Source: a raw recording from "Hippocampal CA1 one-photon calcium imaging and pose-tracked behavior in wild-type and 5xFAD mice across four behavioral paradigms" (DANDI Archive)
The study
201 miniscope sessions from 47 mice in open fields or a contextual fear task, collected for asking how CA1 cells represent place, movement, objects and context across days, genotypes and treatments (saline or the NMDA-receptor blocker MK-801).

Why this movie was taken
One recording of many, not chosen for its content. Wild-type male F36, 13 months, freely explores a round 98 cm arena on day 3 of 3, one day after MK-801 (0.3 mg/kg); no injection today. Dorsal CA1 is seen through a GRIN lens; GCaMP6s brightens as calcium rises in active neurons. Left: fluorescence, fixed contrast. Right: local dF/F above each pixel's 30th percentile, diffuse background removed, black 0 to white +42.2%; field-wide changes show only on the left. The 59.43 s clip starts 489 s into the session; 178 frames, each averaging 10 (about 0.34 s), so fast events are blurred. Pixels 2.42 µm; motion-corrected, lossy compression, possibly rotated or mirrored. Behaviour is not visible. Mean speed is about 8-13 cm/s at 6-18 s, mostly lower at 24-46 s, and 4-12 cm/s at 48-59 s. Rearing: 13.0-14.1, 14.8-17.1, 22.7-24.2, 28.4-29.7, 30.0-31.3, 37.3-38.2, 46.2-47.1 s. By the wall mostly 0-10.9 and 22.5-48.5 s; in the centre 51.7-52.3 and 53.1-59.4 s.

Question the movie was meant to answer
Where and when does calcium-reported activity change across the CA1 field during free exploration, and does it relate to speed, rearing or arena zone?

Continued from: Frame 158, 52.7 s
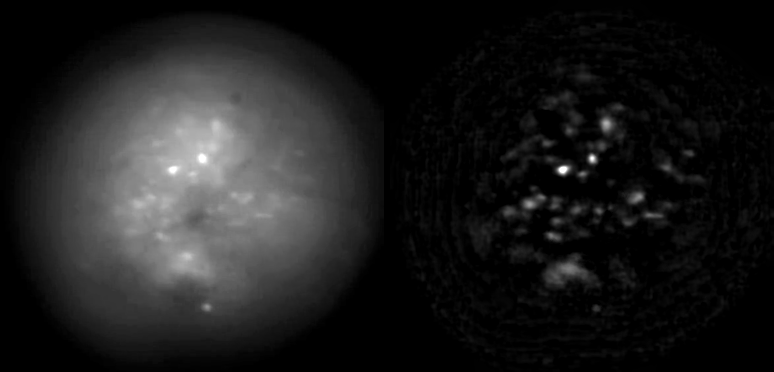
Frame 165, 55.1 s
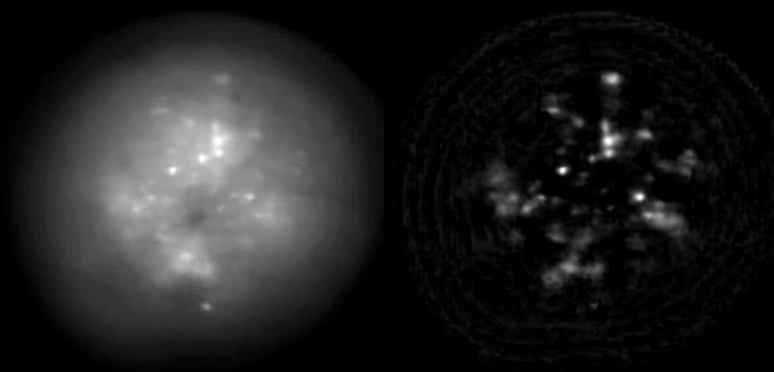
CA1 hands activity to a new, widely spread set of neurons as the mouse moves through the arena centre without rearing. A small cluster beside the centre brightens at 53.1-53.4 s, then dims. A soma across the centre, already moderately active since about 51.7 s, climbs from 53.4 s to a strong peak at 53.7 s and stays bright, while the strongest soma noted earlier slowly weakens, probably as its spiking slows and calcium is cleared.

By 54.4 s a far-upper source, faint at 53.7 s, and a row of adjacent somata above the centre have surged. The row keeps strengthening to 55.1 s, with a faint band toward the far-upper source that could be neuropil or a process. Diffuse patches on both sides also build in raw fluorescence and dF/F, probably neuropil and out-of-focus cells.

This larger surge follows re-entry to the centre at 53.1 s. The brief visit at 51.7-52.3 s shared the soma across the centre, but the far-upper source and most of the row stayed quiet then, which argues against one uniform centre signal. Successive place fields fit better; renewed running or shared population input remain possible.

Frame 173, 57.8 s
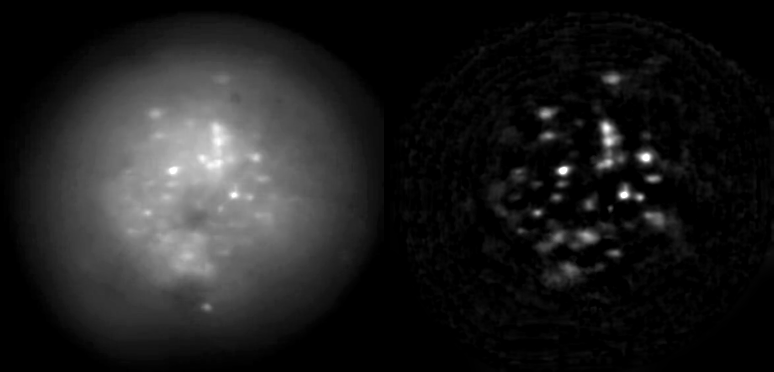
CA1 turns over its active cells in staggered steps while the mouse stays in the arena centre without rearing, so this turnover needs no zone change or rear. Between 55.4 and 56.1 s a soma beside the centre surges close to the display limit, with dimmer sources touching it and others lower down. The previously bright soma next to it weakens, then brightens again by 56.7 s before fading, probably a second burst. A soma on the opposite side peaks at 56.4 s and fades by 57.4 s, fitting a short burst.

By 57.4 s the soma to one side above the centre, which had dimmed until 56.7 s, is bright again, probably from a second burst, and another soma across from it has surged. An upper source and one at the base of the row follow at 57.8 s, while activity within the row shifts toward its upper end, supporting separate cells.

Meanwhile the diffuse side patches and raw haze fade, probably as neuropil and out-of-focus cells clear calcium. Successive place fields or changing heading remain plausible; position is unseen.

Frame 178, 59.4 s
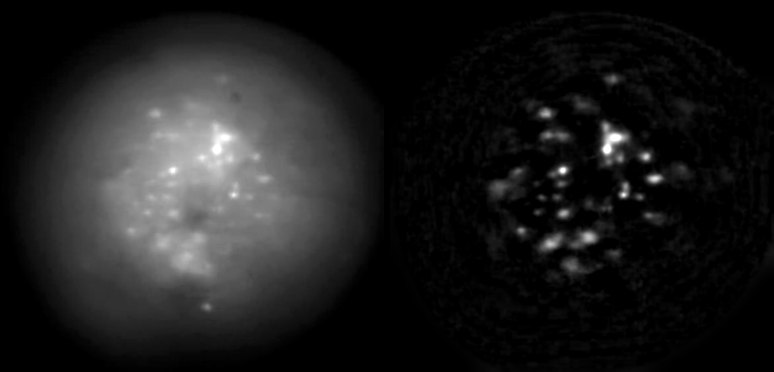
CA1 ends the clip still exchanging active neurons, with the mouse in the arena centre and not rearing. Little changes until 58.4 s except slow dimming. By 58.8 s two closely spaced sources within and beside the row above the centre surge to the display limit and brighten in raw fluorescence too. They stay high to 59.4 s, through continued spiking or slow GCaMP6s decay. Shared input could explain their joint onset, but scattered light between such close cells may exaggerate it.

A small lower side soma also appears at 58.8 s. By 59.4 s a soma below the centre, a lower-field source and one at the opposite side strengthen, while the bright somata flanking the centre fade, probably clearing calcium.

Again no boundary crossing or rear accompanies the change. Across the clip, which cells are active turns over in both zones and at differing speeds, which fits place or view coding better than one uniform signal per cell. Total raw fluorescence, by contrast, tends to rise in the seconds after faster movement, so speed may set how much activity there is. Without position or repeated passes, this remains an inference.

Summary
CA1 pyramidal cells integrate CA3 and entorhinal input under local inhibition, so few fire strongly at once; GCaMP6s reports bursts as fast calcium rises with slow decays. The CAG promoter is not specific to pyramidal cells, so some sources may be interneurons. Throughout the clip, CA1 passed activity among small, changing sets of neurons. About ten sources were active at 0.0 s, and recruitment grew in steps from 8.4 to 13.4 s during faster running. One side-field neuron switched on at 12.4-12.8 s, stayed high to about 16.5 s and then decayed gradually while others around it turned over. Scattered sets followed at 18.8-20.8 s and 22.5-26.2 s. A steadier set held from about 28 s, with new cells joining at 30.6-30.9 s; spread-out groups rose at 32.6-34.6 s beside the wall. A lower-field neuron dominated the quietest phase (43-46 s), before renewed recruitment at 46.7-48.7 s. Turnover continued in the arena centre to 59.4 s. Raw fluorescence across the field often rose with the somata, probably from neuropil and out-of-focus cells.

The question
Partly answered. Selected somata and patches changed across the field every few seconds. Overall activity is related to speed: whole-field raw fluorescence tracked it best about 2 s later (r about 0.7 over 2 s bins), as slow calcium signals would. One minute is short; a similar trend appears in another wild-type mouse and, with body motion, in this mouse in another chamber, but not in two 5xFAD recordings. Speed does not say which cells respond. Rears had no consistent effect: active-source counts changed little around six of seven, and the rise at 46.7 s merged into running. Different rears recruited different cells, including new ones at 30.6-30.9 s. Fewer measured sites were active by the wall (about 11 on average) than in the middle or centre (about 16), but zone is confounded with speed and time. Surges preceded wall exit (10.4-10.7, 46.7 s). One soma site beside the centre brightened five times by the wall (1.0, 9.4, 24.8, 41.0, 47.0 s) and again in the centre (57 s), so it is not zone-exclusive. Place or view coding is plausible but untested, as position is unseen.

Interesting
1. A far-lower soma stays bright in raw fluorescence throughout, with little dF/F apart from a modest rise peaking near 48 s. It could have high resting calcium or indicator expression, be unhealthy, or be a tonically firing interneuron. The high baseline is clear; the cause is unknown. Full-session traces, histology and cell-type labelling could test this.

2. The side-field neuron switched on about half a second before one rear, climbed during the next and declined around its landing (17.1 s), but did not repeat this at later rears. Its drive probably lasted about four seconds, with slow clearance after. It could reflect a broad place field, repeated bursting or another behavioural variable. Spike inference and rate maps over repeated passes, with rears separated, would help.

3. Distant neurons rose nearly together at 32.6 and 33.9-34.6 s, around a brief movement bout by the wall. Shared input is possible; awake reactivation is less favoured. In voltage imaging during novel exploration, synchronous CA1 ensembles occurred during both immobility and locomotion, outside contralateral ripples (PMC12517686), so synchrony alone would not show replay. Confidence is low at 0.34 s averaging. Full-rate imaging with hippocampal field recordings, source-separated traces and time-shuffled controls could test this.

